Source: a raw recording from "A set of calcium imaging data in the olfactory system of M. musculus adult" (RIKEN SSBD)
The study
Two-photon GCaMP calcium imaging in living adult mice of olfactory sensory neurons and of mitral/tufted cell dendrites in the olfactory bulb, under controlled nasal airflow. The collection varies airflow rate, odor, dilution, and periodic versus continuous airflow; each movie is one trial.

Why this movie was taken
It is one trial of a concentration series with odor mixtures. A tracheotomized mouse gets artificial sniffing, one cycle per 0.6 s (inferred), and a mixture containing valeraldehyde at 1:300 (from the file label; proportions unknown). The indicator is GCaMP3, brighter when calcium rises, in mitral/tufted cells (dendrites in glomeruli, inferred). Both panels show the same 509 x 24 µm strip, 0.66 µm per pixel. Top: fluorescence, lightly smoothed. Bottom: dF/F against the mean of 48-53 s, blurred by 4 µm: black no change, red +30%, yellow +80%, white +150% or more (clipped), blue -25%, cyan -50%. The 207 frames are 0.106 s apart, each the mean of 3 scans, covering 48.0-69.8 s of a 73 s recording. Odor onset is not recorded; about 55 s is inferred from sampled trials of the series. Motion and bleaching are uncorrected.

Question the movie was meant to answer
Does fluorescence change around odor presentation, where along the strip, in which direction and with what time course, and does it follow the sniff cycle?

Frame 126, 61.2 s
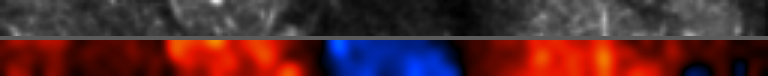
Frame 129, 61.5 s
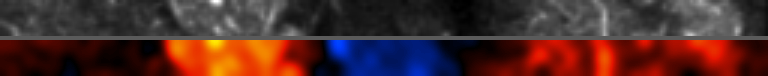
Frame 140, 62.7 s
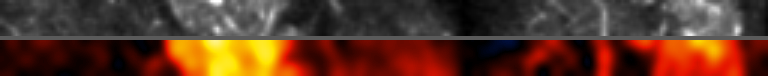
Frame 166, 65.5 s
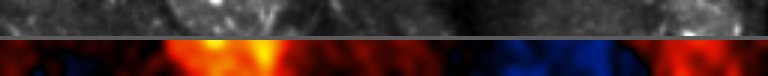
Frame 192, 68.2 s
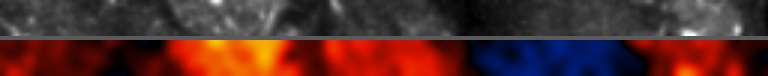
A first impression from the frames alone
After its response the third glomerulus loses even its resting sniff beat for the rest of the record. Seen: after its last pulse near 60.6 s no sniff pulse returns. Calcium falls below baseline after 63.8 s and stays about 7-8% low in a sharply bounded territory while the first, second, end patch and flanks beat. Inference: airflow-driven input appears to be cut as well as odor-driven input. Desensitized or depolarization-blocked sensory neurons, presynaptic inhibition of their axons, or long after-hyperpolarization of mitral/tufted cells could each do this. If sensory neurons are refractory, odor would erase a mechanosensory response carried by the same cells.

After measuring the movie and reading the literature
One glomerulus loses its sniff rhythm after odor
In one mouse, one small unit of the brain's smell center almost stopped following the rhythm of air through the nose for about six seconds after a strong odor ended (two of two strong-odor trials), while its neighbors kept pulsing; after a weaker odor (one trial) the rhythm dipped and mostly returned within seconds.

The test that would settle the cause, imaging sensory axons with blank trials, could not be run here. What follows is one glomerulus in one mouse, in three trials.

At rest, with clean artificial sniffs, the third glomerulus pulses with the airflow at 7.45%. The 1:300 mixture drives it strongly, with clear pulses until 60.5 s. Then the rhythm almost stops: 0.65% at 61.7-63.8 s, 0.89% at 64-66.9 s and 1.83% at 66.9-69.9 s, or 9, 12 and 25% of rest. Resting windows of the same length never fall below 6.16%. All 7 blocks across its core fall below half of their resting beat and none of 31 blocks elsewhere does, so airflow had not stopped. Each frame averages only 0.1 s of a 0.6 s cycle and neighbors share the frames, so averaging or display cannot have made this; nor can motion, at most 0.3 px. The reader's observation is real, except that a weak beat returns from about 67 s.

It repeats. The benzaldehyde 1:900 mixture gives the same loss (6.56 to 0.62, 0.51, then 2.07%). The 1:2700 mixture excites this glomerulus less (65% against 170 and 189%) and leaves a brief dip to 1.91% that recovers to 6.35 of 7.64%. With two mixtures and one trial each, this is a graded pattern, not a dose series.

Calcium also sags by 7-8% on the movie's color scale. In the two strong trials the beat is already lost while the dimmer half of the core is near baseline, but in the weak trial the two coincide. The second glomerulus in the weak trial sags by 19.6% and keeps 73% of its beat, so a sag need not abolish a beat.

The cause is untested. Loss of rhythmic input is the simplest reading, and fits published links between suppression and reduced glutamate and between habituation and the periphery. Several measurements go against it: the equally excited first glomerulus keeps its beat in all three trials; the third was never blocked during odor; and some thin processes stay bright for 2-3 s, with a beat that is largely kept in one trial. Inhibition within the bulb is a serious rival, because neighbors are unusually active after odor.

That odor erases a mechanosensory response carried by the same neurons is therefore inference. The nearest paper opened, PMC4585128, shows odor responses habituating for minutes; what remains new is loss of the odor-free airflow beat in a single glomerulus. The probable source paper could not be read.

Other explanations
1. Bulb inhibition (lateral or presynaptic), about 33%. For: first, second and end patch are raised after odor while the third is silent in both strong trials (111, 43, 46% in Val300 at 64-66.9 s), and there is a tonic sag. Against, weakly: in Bz2700 the third regains 67% of its beat while those three are still at 20-23%; but that is much less raised, so it does not exclude inhibition.

2. Cell-intrinsic after-hyperpolarization or depolarization block of mitral/tufted cells, about 15%. For: the sag and the bright plateau in a few processes. Against: nearly all of the territory would have to agree, and the dimmer half loses its beat near baseline.

3. Threshold nonlinearity (spike threshold or GCaMP3) hiding a continuing input; overlaps with 1 and 2. Against: second glomerulus keeps 73% of its beat at -19.6%. Not excluded.

4. Lingering odor suppressing this receptor type. Counted in the main explanation; activity elsewhere after offset fits lingering odor or afterdischarge equally well.

5. Artefact, under 3%. Stopped airflow, drift, bleaching and display do not fit a glomerulus-bounded loss with neighbors beating and core shifts of at most 0.3 px.

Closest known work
Nearest opened: PMC4585128 (passages). GCaMP2 in mouse glomeruli; 30 s of odor lowers later odor responses for minutes, attributed to reduced sensory input. Same: reduced glomerular signal after odor, peripheral adaptation proposed. Differs: tests odor responses, not the odor-free airflow beat; minutes rather than seconds. What is left as new: near-complete loss of the resting airflow beat after odor in one glomerulus, with neighbors spared.
PMC8059884 (passages): mitral/tufted suppression usually accompanied by reduced glutamate; names sensory adaptation, receptor-level inhibition and loss of external tufted drive. Differs: in the passages read, suppression is scored from odor onset to 0.5 s after offset.
PMC7378796 (passages): resting sniff-locking of sensory, mitral and tufted cells. No passage read concerns its loss after odor.
PMC13116878 (passages): basal glomerular activity partly driven by airflow; long continuous odor did not significantly change it. Slow ratio imaging, no sniff resolution.
PMC6666444 (Lecoq 2009, peripheral adaptation at high odor): not available, known only by citation.

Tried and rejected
- Not runnable: blanks, sensory axon imaging, second pulse, drugs, longer records. Another label (42) was refused.
- Loss of airflow: rejected; flank peaks continue every ~0.6 s to 69.5 s.
- Motion, splicing, saturation: rejected.
- Display and averaging: each frame averages 3 scans (0.106 s) and a cycle spans about 5.7 frames, so averaging cannot remove the beat from one territory only; neighbors in the same frames keep it. The excerpt ends at 69.8 s, so full recovery was not seen in the strong trials.
- Total absence of beat to the end: rejected.
- My earlier statement that the core is above baseline when the beat is lost: narrowed; thin processes carry that mean, and Bz2700 does not show the order.
- Beatless plateau in thin processes: not consistent; Bz900 keeps 3.42 of 4.51%.
- Clean dose series: not established; two mixtures, one trial each.
- Second glomerulus loses beat during odor in Val300 only (5.41 against 16.43%), so loss of beat is not unique to the post-odor third.
- Searches found no direct report; the search budget is used up.

